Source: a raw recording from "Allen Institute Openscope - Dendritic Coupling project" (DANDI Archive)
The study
Awake head-fixed mice, free to run on a wheel, watch Gabor sequences and natural movies whose learned patterns are violated in later sessions. Two depths of visual cortex are imaged together by two-photon mesoscope to ask how apical dendrites and cell bodies are coupled.

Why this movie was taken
One of many recordings in the collection; this excerpt was not chosen for its content and may be uneventful. Female mouse 647715 (Rbp4-Cre;Camk2a-tTA;Ai93, 159 days), lateromedial visual area; GCaMP6f in layer 5 pyramidal neurons, brighter when calcium rises. Left: nominal 45 µm, aimed at apical dendrites. Right: nominal 352 µm, aimed at cell bodies. Contrast is fixed but separate per panel; a bright cell may ghost at the same spot in the other panel. Clip 0 to 50.12 s, 160 frames, about 0.3 s each (three raw 9.5 Hz frames averaged), motion-corrected and denoised, so fast transients are blurred. Scale not recorded. Stimuli: 'worms' forward then reversed 0.7-9.7 s; 'Touch of Evil' reversed 10.7-19.7 s; 'flower' forward 20.7-29.7 s; 'flower' reversed 30.7-39.8 s; 'worms' reversed then forward 40.8-49.8 s; blank between. Wheel speed about 0, except a mean of -2 cm/s at 25-27.5 s.

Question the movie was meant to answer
Does calcium signal in either plane change during forward or reversed movies, where and when, and do the two planes change together?

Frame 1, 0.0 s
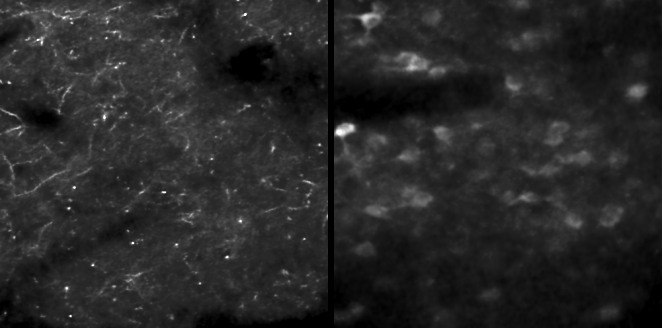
Layer 5 pyramidal neurons are the output cells of this visual area. Each sends an apical dendrite up to a tuft in layer 1, where feedback from other cortical areas typically arrives, while feedforward and local input lands largely nearer the soma. In other studies, strong tuft input combined with somatic spiking can trigger dendritic calcium spikes and bursts. Coupling is lopsided: in primary visual cortex, about 40% of somatic calcium transients faded before reaching the tuft, but only 1.4% of tuft transients lacked a somatic partner [PMC6974354]. GCaMP6f reports calcium entry through voltage-gated channels during spikes, plus NMDA receptor-dependent entry in dendrites. Forward and reversed movies will test whether changing temporal order drives either compartment, and whether both respond together.

The mouse is still and the first movie has not begun, so this is a brief baseline. In the superficial plane, thin branching dendrites run through a dim neuropil, with small bright puncta that are probably dendrites cut in cross-section, though some could be autofluorescent. In the deep plane, scattered somata show moderate signal, several as rings because the sensor is largely excluded from the nucleus. Dark, unlabelled gaps are probably blood vessels or their shadows. One soma beside the deep gap far outshines its neighbours, with a process leaving it; a single frame cannot separate high calcium from high sensor expression.

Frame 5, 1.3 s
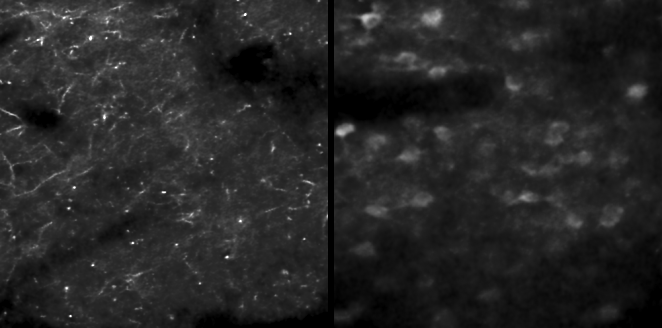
Layer 5 neurons are firing sparsely and at different times, and some of this activity came before the movie. The bright soma beside the deep gap rose to a peak at about 0.3 s, its process brightening with it, then fell steadily to well below its starting level by 1.3 s. This settles the earlier question: much of its brightness was calcium, probably from a brief spike burst, followed by extrusion and buffering plus GCaMP6f unbinding. The cell across the gap was already dimming from the first frame. Both events began before movie onset at 0.7 s, so they are spontaneous or left over from earlier input.

After onset, one soma near the upper edge of the deep plane brightens abruptly at 1.3 s. In the same frame a few puncta light up in the superficial plane, roughly above it but not exactly aligned. They could be tuft branches activated together with the soma, but one coincidence cannot establish shared identity or a visual response. Most other somata and dendrites are unchanged.

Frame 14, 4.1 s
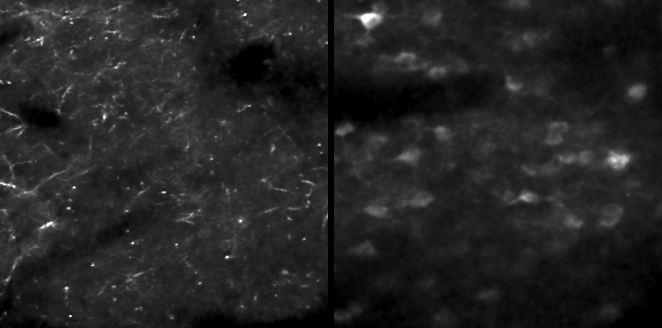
Early in the "worms" block, which opens forward, layer 5 neurons keep firing sparsely and one after another rather than as a population. The upper-edge soma that brightened at 1.3 s peaks at 1.6 s and decays, and a soma at the lower edge of the deep plane peaks near 1.9 s and fades within about a second. By 3.2 s, another upper-edge soma and its proximal processes brighten strongly, probably from a spike burst, as a spindle-shaped mid-field cell peaks. Both then decline while a far mid-field soma rises from 3.8 to 4.1 s. These staggered times could reflect tuning to different movie moments or ongoing activity; one presentation cannot tell.

Lower mid-field dendrites flash at 2.8 s and dim by 3.2 s, just before the spindle cell beneath them peaks; shared identity is possible but unproven. The superficial glow at 3.2 s exactly matches the bursting upper-edge soma's location, so it is probably ghosting, not tuft activity. Several dendrites near one side brighten from 3.8 to 4.1 s, starting with one short segment, without a matching soma below. Tuft events without a somatic partner are rare in primary visual cortex [PMC6974354], so they more probably belong to an unimaged soma than to purely local calcium entry. The soma rising simultaneously lies across the field, making shared identity doubtful.

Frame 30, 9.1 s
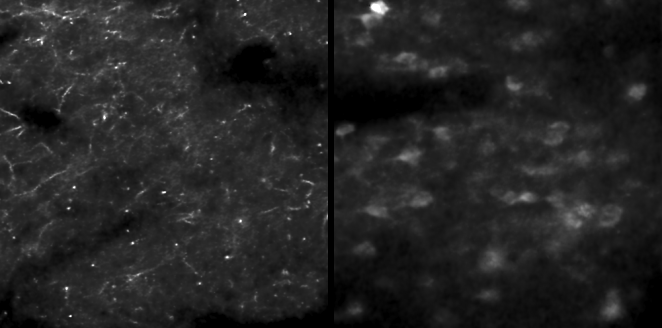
Layer 5 neurons still fire sparsely as the "worms" block nears its end, by now probably in its reversed part, but one cell fires repeatedly. The spindle-shaped mid-field cell, which already peaked at 3.2 s, peaks again at 5.0, 6.3 and 8.2 s with troughs near 5.7 and 7.6 s, so it probably fired at least three more bursts. Their uneven spacing, 1.3 to 1.9 s, favours changing drive, such as recurring movie features, over a fixed internal rhythm. The near-edge soma below the deep gap that was bright at 0.3 s fires again at 4.7 s, and a neighbour of the spindle cell at 5.7 s. An upper-edge soma bursts at 6.6 s and more strongly by 9.1 s, when several lower-field somata are active with it, a looser grouping than before.

The earlier dendrites have dimmed, and at 5.0 s several branches on the opposite side light up together, then fade by 5.7 s. Their joint timing suggests one tuft, or branches sharing input. They coincide with one spindle-cell burst but not with others of similar brightness, so they probably belong to another neuron. From 6.6 to 7.2 s an upper-edge branch brightens close to the bursting upper-edge soma; its elongated shape is not a ghost of the cell. It stays dim during that soma's stronger burst at 9.1 s, so either the two are unrelated or tuft coupling varies between bursts.

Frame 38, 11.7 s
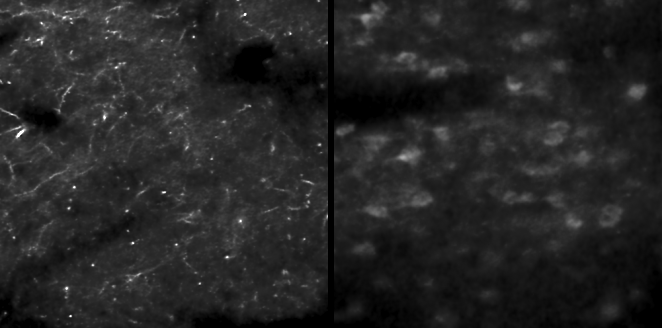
Layer 5 output falls into a lull across the blank between movies. The somata active together at 9.1 s fade on staggered schedules: a cell in the cluster beside the spindle cell is already dimming at 9.5 s, before the movie ends, while the upper-edge and lower-field cells mostly fall between 9.5 and 10.4 s. One lower-edge soma starts to brighten at 9.5 s, peaks at 9.8 s and is nearly dark by 10.4 s. The spindle cell also fades and does not burst again. Losing visual drive may contribute, but part of the decline began earlier and sensor decay outlasts spiking, so this is not clearly an offset response.

The reversed "Touch of Evil" movie evokes no population response in its first second; one mid-field soma brightens slightly by 11.7 s. In the superficial plane, a short dendritic segment beside the small vessel gap brightens from 11.3 s, about 0.6 s into the film, and peaks at 11.7 s while its neighbours change little. The soma below shows no matching rise, so ghosting is unlikely. A branch of an unimaged cell, or local calcium entry, could explain it.

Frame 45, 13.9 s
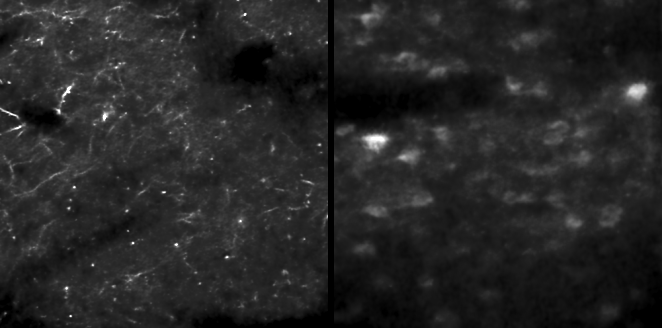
During the reversed "Touch of Evil" movie, layer 5 output stays sparse but is no longer in a lull. A soma just below the deep vessel gap, dim at 11.7 s, jumps up at 12.0 s and decays by 13.2 s. It then brightens more strongly at 13.6 s and stays bright at 13.9 s, probably two separate spike bursts. Its neighbour instead climbs gradually from 11.3 to 12.3 s and stays elevated, so the two do not simply follow one shared drive. A soma at the far side brightens at 13.9 s.

In the superficial plane, the segment that peaked at 11.7 s dims at 12.0 s and has faded by 12.3 s. At 13.9 s, a branch across the small vessel gap, a nearby branch and a bright spot light up together, probably one tuft or shared input. Their shapes and positions match neither active soma, arguing against ghosting. They follow the twice-active soma's second burst by one frame, but nothing comparable followed its first, so either they belong to another cell or tuft coupling varies between bursts.

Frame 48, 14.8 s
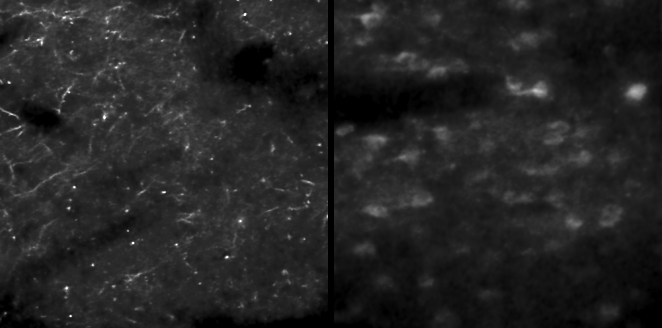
Layer 5 activity passes from one cell to another as the reversed "Touch of Evil" movie continues. The soma below the deep gap falls steadily from 13.9 s and has lost most of its rise by 14.8 s, so its second burst has ended. The far-side soma peaks slightly later, at 14.2 s, and loses about half of its rise by 14.8 s. This somewhat slower fall could come from a few later spikes or from slower calcium clearance, and does not require sustained firing. Two somata sit at the end of the deep gap, apparently joined by a thin process; the one nearer the far side brightens at 14.5 s and further at 14.8 s, while its partner stays flat.

In the superficial plane, the branches and bright spot active at 13.9 s hold until 14.2 s and then fade together. They rose and fell about one frame after the soma below the gap. Thin dendrites usually clear calcium faster than somata, so this lag weakens the pairing, although a delayed dendritic event is possible. A mid-field dendritic segment flashes at 14.2 s and dims by 14.5 s, just before the gap-end soma rises, without a matching soma below it. The planes therefore still show no clear coupling.

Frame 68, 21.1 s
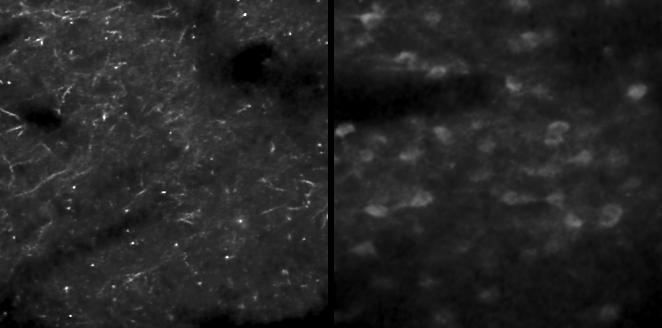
Layer 5 output stays sparse through the rest of the reversed "Touch of Evil" movie. The far-side member of the pair by the deep gap falls by 15.8 s, rises weakly near 17.3 s and is dim at 18.9 s, then jumps by 19.5 s to a peak at 19.9 s, while its partner stays flat. The two therefore probably fire independently despite the process between them. A lower-field soma peaks near 16.7 s, an upper-edge soma at 18.3 s and a ring-shaped mid-field soma at 18.6 s.

The near-edge soma below the gap, the cell that fired at 0.3 and 4.7 s, jumps together with the pair cell. Both rises are already large in the average starting at 19.5 s, which straddles the movie's end at 19.7 s, and both are falling by 20.2 s. That leaves little time for a response to the blank, so late movie images or ongoing activity explain them better. Both dim by 21.1 s, with no population response yet to forward "flower".

The far-side soma keeps a shallow tail for several seconds after its peak, too slow for GCaMP6f decay alone, suggesting tapering spiking on a high baseline. Superficial dendrites show no comparable event, so these somatic bursts have no visible tuft counterpart.

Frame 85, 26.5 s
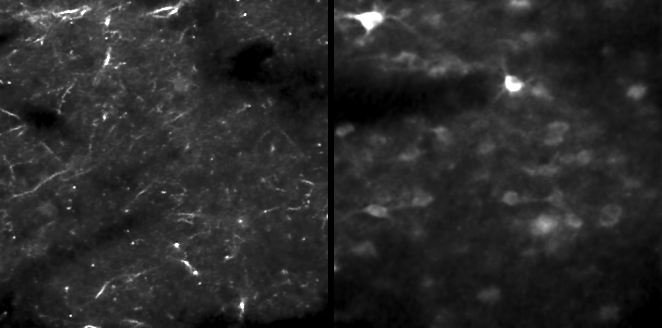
Layer 5 output shifts from sparse, sequential firing to strong activity in both planes late in forward "flower". One of two strand-joined lower-field somata fires at 21.4 s. A small soma below the deep gap and an upper-edge soma then peak together at 22.4 s, about 1.7 s into the film, while a ring-shaped pair in the lower field brightens near 22.1 and 23.0 s. A mid-field soma builds from 24.0 s, peaks near 25.2 s and falls by 26.5 s. The upper-edge soma that burst at 3.2 s bursts again by 24.6 s and is intense at 26.5 s, joined by a soma at the gap's end whose proximal dendrites light up, probably through intense spiking.

By 26.5 s, widely separated superficial branches are bright together, a few of them already rising at 26.2 s, in the clearest joint event so far. Their elongated shapes argue against ghosting, which probably explains only a faint round glow above the gap-end soma. The upper-edge soma's burst at 24.6 s had no comparable superficial partner, so somatic firing alone may not recruit these branches, if any are its own.

Slight wheel movement occurs around this time, so arousal or motor input could contribute as much as the movie. A small focal shift is possible but would not readily explain such selective brightening.

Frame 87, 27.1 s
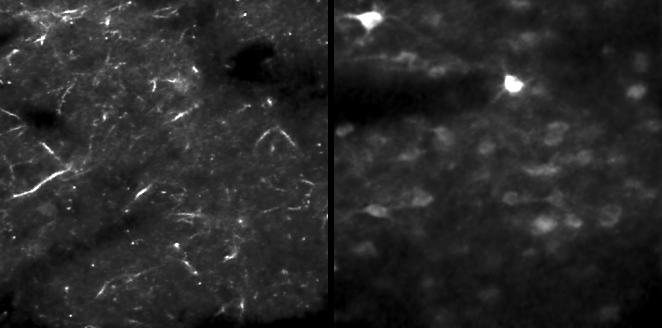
Superficial dendrites are being recruited in overlapping groups rather than as one field-wide event. Most branches active at 26.5 s stay bright or strengthen at 26.8 s and dim at 27.1 s; only a few, including the upright segment above the small vessel, are already falling at 26.8 s. In that same frame a long branch below the vessel, a short neighbour and a mid-field segment brighten abruptly, and they stay bright at 27.1 s. A third set joins at 27.1 s: a bent branch below the large vessel, a hooked segment and an oblique one. Each set is probably one tuft, or several sharing input, with calcium entering along long stretches of dendrite. The spiny dendrite beside the small vessel and many puncta barely change, arguing against a focal shift.

In the deep plane, the gap-end soma brightens further at 26.8 s, alongside the second set, and stays bright, while the upper-edge soma eases by 27.1 s. Activity is therefore elevated in both planes, but branch-to-soma pairing remains unproven. Arousal accompanying wheel movement could raise tuft excitability, as could the movie.

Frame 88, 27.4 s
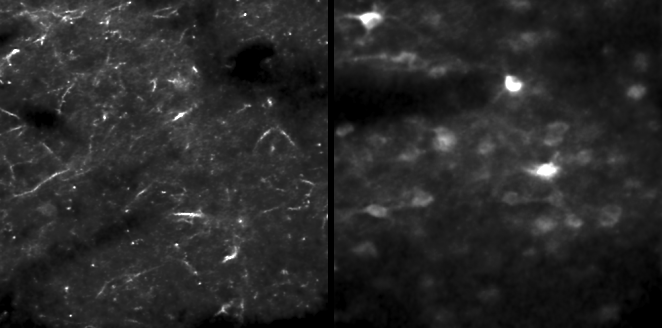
The wave of activity keeps moving to new cells and branches rather than spreading across the whole population. A tapered mid-field soma, quiet until 27.1 s, becomes one of the brightest somata within one frame, and calcium also rises in its proximal processes, probably from a strong spike burst. It is not the spindle cell that fired repeatedly during "worms"; that cell lies just below it and stays dim, so these are two neurons active in different films. A soma below the deep gap rises more modestly. The upper-edge soma fades and the gap-end soma begins to ease, its darker nuclear notch becoming clearer.

In the superficial plane, the long branch below the small vessel, its short neighbour and the mid-field segment dim together, which supports their sharing a tuft or input. Meanwhile a short lower-field segment, the hooked segment and a branch near the lower edge brighten. None matches the tapered soma's position, so ghosting is unlikely. They could include its tuft, but several groups are changing at once, so one coincidence is weak evidence. Both planes remain active as the wheel movement ends, leaving arousal and the movie inseparable as causes.

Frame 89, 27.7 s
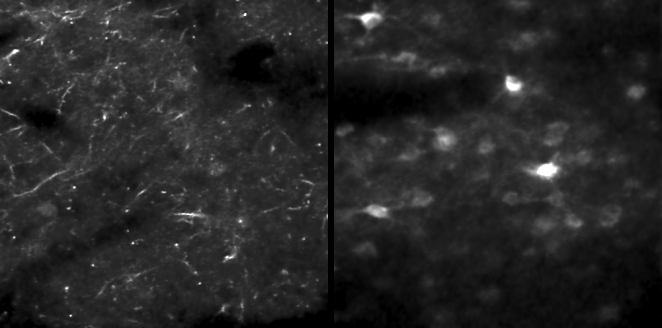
The superficial wave is subsiding while layer 5 somata stay active, so calcium in the two planes separates again. The mid-field segment, the bent branch below the large vessel, the hooked segment and the branches near the lower edge all dim together by 27.7 s, and no new dendritic set replaces them. The short lower-field segment weakens but persists. Thin dendrites usually clear calcium quickly because of their high surface-to-volume ratio, so one interval without new entry could account for much of this fall.

In the deep plane, the tapered mid-field soma stays near its peak, probably through continued spiking, although display saturation could hide a small decline. A lower-field soma brightens with the process leaving it, while the neighbour along the same strand dims, so the two are driven separately. The gap-end and upper-edge somata ease. Faint round superficial glows above the tapered and lower-field somata are probably ghosts. The dendritic decline follows the wheel movement, but the film is still playing, so waning arousal is only one possible cause.

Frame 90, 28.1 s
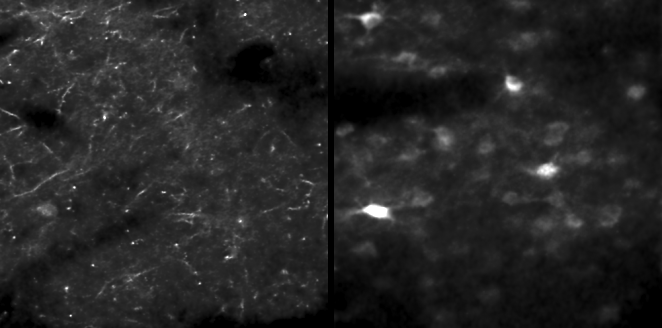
Strong firing passes from the tapered mid-field soma to the lower-field soma, while the superficial dendrites keep quieting. The lower-field soma, already rising at 27.7 s, becomes the brightest cell in the deep plane by 28.1 s, and its short proximal processes brighten with it. Calcium climbing over successive frames suggests sustained or intensifying spiking, although clipping hides the peak. Its neighbour along the strand still does not follow. The tapered soma dims, so its burst has probably ended; the soma below the deep gap also dims, and the gap-end soma keeps easing.

In the superficial plane, the short lower-field segment that had persisted fades, and no new branches light up. The round glow above the lower-field soma strengthens as that above the tapered soma weakens, supporting ghosting rather than tuft activity. This strong somatic event therefore has no visible tuft partner, though its tuft may lie outside the imaged plane. It peaks after the wheel movement, with the film still playing, so its cause remains open.

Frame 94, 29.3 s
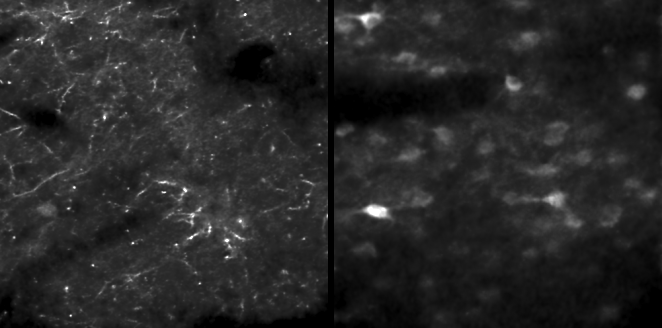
A single tuft-like arbor now becomes strongly active in the superficial plane, with the best candidate soma partner so far. Many converging branches in its lower mid-field, nearly quiet through 29.0 s, brighten together at 29.3 s. Calcium entering the whole cluster within one frame suggests a regenerative dendritic event or back-propagating spikes in one tuft, although neighbouring tufts sharing input could look the same. Nearly beneath it, a soma just below the tapered mid-field cell begins to rise at 29.0 s and brightens further at 29.3 s with the process beside it. The branching pattern cannot be a somatic ghost. Shared identity is plausible but unproven: the soma's slight lead hints at spiking first, but the same soma rose more weakly near 22 s with no arbor event.

Meanwhile the tapered cell returns close to baseline. The bright lower-field soma holds until 29.0 s, then eases, its superficial ghost fading too. Wheel movement has ended, so running cannot directly explain this event; the film is still playing.

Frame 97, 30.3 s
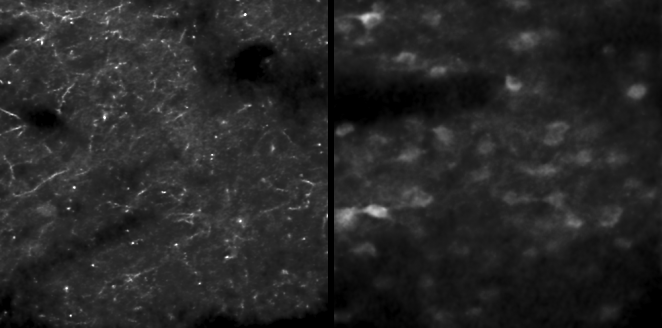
The tuft-like arbor's event ends around movie offset, and its candidate soma does not follow the same time course. That soma, just below the tapered mid-field cell, is already much dimmer at 29.6 s, while the arbor stays bright, collapses by 29.9 s and leaves only weak branches by 30.3 s. A soma that rises and falls slightly earlier could belong to the same neuron if the tuft sustained a regenerative event after somatic spiking eased. But thin dendrites usually clear calcium faster than somata, so the arbor outlasting the soma also weakens the pairing; separate cells remain possible.

The lower-field soma keeps fading, consistent with its burst ending and calcium being cleared. Beside it, at the field edge, another soma brightens by 30.3 s, probably from new spiking, with no comparable superficial partner. "Flower" ended near 29.7 s, so this could be an offset response in one cell or ongoing activity. The candidate soma's decline began before the blank, so lost visual drive cannot explain it.

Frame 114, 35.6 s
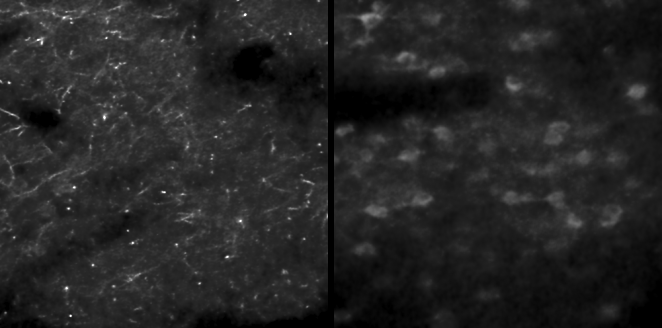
The network shifts from the strong activity late in forward "flower" back to sparse, sequential firing early in its reversal. The lower-field soma is the exception: its fading signal rebounds by 30.6 s, peaks at 30.9 s, then decays over several seconds. The rebound begins at about film onset (30.7 s), which leaves little time for a visual response, so continued bursting is at least as likely as drive by the repeated closing images. The field-edge soma beside it is already falling by 30.9 s, so they do not fire together.

Brief events follow in a far lower soma at 30.9-31.2 s, a lower-corner soma at 32.8 s and an upper-edge soma at 34.3 s. At 34.7 s the arbor's candidate soma fires again, at about half its earlier strength, yet the arbor stays at baseline, which further weakens that pairing unless only stronger bursts reach the tuft.

In the superficial plane, a bright spot and short branch near the upper edge, the pair that lit at 1.3 s, brighten again from 31.2 to 31.5 s with dendrites near one side, this time without the upper-edge soma. A star-shaped dendritic cluster and lower-edge branches follow at 31.8-32.1 s and fade by 32.8 s. None has an aligned active soma. By 35.6 s both planes are quiet, with no sustained population response to reversal.

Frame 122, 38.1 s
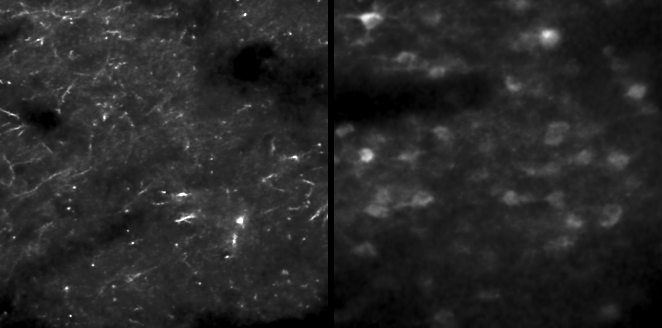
The lull during reversed "flower" ends as dendrites and then somata become active in succession. Short dendritic segments in an upper corner brighten together by 36.6 s and fade by 37.2 s, just as a soma nearly beneath them rises sharply with its proximal dendrites. Tuft input preceding somatic spiking could explain this order, but the strong somatic burst leaves these branches dim, so the two may belong to different neurons. That soma peaks at 37.5 s and eases by 38.1 s.

A looser joint event then builds. From 37.8 to 38.1 s, lower mid-field dendrites, a large bright spot and a beaded process brighten, joined by branches toward the far side. A second upper-edge soma, one below the deep gap and, weakly, one in the far mid-field rise over the same interval. The first two are the cells that fired together about 1.7 s into forward "flower"; reversal should bring those images back about 1.7 s before the end, near 38.1 s. Both also fired at the matching points of forward and reversed "flower" in another recording of this mouse three days earlier. They therefore probably respond to particular images, whichever way the film runs. The wheel is still, so running is not required.

A joined-pair soma near the brightening segments peaks at 37.8 s and dims while they strengthen, which argues against ghosting. The soma under the bright spot barely changes.

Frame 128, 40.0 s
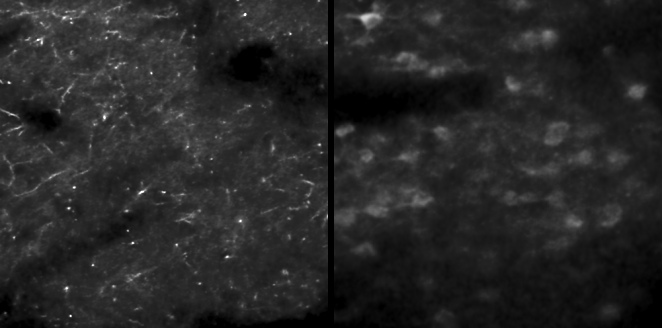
The joint event dissolves in stages, with dendrites falling before somata. The lower mid-field dendrites, bright spot and beaded process collapse by 38.5 s, while the far-side branches hold until then and fade by 38.8 s, so at least two dendritic groups were probably driven separately. The soma below the deep gap and the second upper-edge soma decline more slowly, mostly after 38.8 s. Slower somatic calcium clearance or continued spiking could explain this lag.

The first upper-edge soma, easing at 38.1 s, instead rebounds to an intense peak at 38.8 s with its proximal dendrites, probably from a new burst, then decays. The upper-corner dendrites do not re-brighten, which further weakens their pairing with it. A lower-field soma flares briefly at 39.1 s without a dendritic partner.

A short superficial segment begins to brighten as the movie ends, near 39.7 s, and by 40.0 s a field-edge soma far from it brightens too. This soma also rose in the blank after forward "flower" (30.3 s) but not after the first two movies. An offset response tied to "flower" in this one cell is therefore possible, though two cases cannot exclude ongoing activity.

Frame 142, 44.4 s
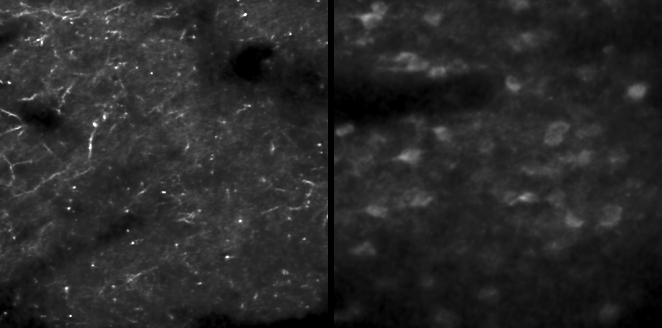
Layer 5 neurons again fire in sequence rather than together as reversed "worms" begins. The field-edge soma peaks at 40.3 s and fades, and the short superficial segment active at 40.0 s is already dim by 40.7 s. After onset, an upper-edge soma brightens transiently at 41.6 s, while the soma below the deep gap rises by 42.2 s and stays elevated through 44.4 s, suggesting continued spiking. The spindle cell that burst repeatedly in the first "worms" block, and stayed near baseline through both "flower" films, builds from 41.6 s to a peak at 42.5 s, then declines. This points to selectivity for "worms". At 43.8 s a soma bordering the deep gap brightens, falling by 44.4 s.

In the superficial plane, the spot and short branch near the upper edge light up at 41.3-41.6 s, the third time they do so about half a second after a film starts (1.3 and 31.2 s before). The upper-edge soma joined them at 1.3 and 41.6 s but not at 31.2 s, so they may share onset-related input without being one cell. At 44.4 s an upright segment beside the small vessel, an adjoining bright spot and a short branch above the vessel brighten together, probably sharing a tuft or input. No matching soma brightens below, arguing against ghosting. Because the somatic bursts are staggered, a common response to movie onset is unlikely.

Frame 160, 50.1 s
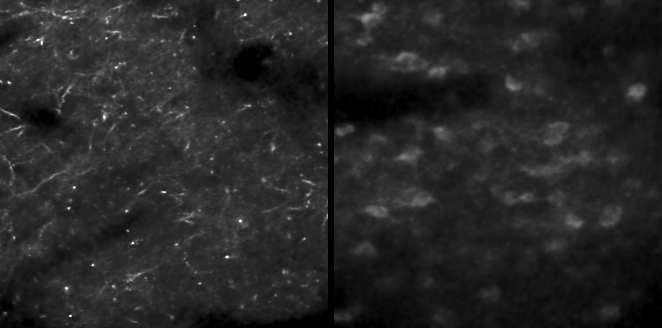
Layer 5 output stays sparse and sequential to the end of "worms", then both planes quiet. A soma just below the deep gap brightens with its forked process from 45.4 s, peaks at 45.7 s and fades by 46.9 s, as an upper-edge soma builds to 46.0 s. A lower-field soma and one at the near edge flare together at 46.3 s; the near-edge cell is dim by 47.3 s, while the lower-field cell declines more slowly. The spindle cell, mildly elevated since its 42.5 s peak, bursts again at 48.2 s and falls by 49.2 s. In this clip it is strongly active only in the two "worms" blocks, and in a recording of this mouse three days earlier it again fired in reversed and forward "worms" but not in the other films. Film content therefore probably drives it in either direction.

In the superficial plane, the upright segment fades by 46.3 s, and an upper-edge branch stays bright from 44.7 to 45.4 s. A small lower-field cluster flashes at 48.5-48.8 s, just after the spindle cell's burst but far from it, as a lower-corner soma fires; no pairing is secure. No population offset response is visible at 50.1 s, so neither plane as a whole tracks movie direction here, and coupling remains unproven.

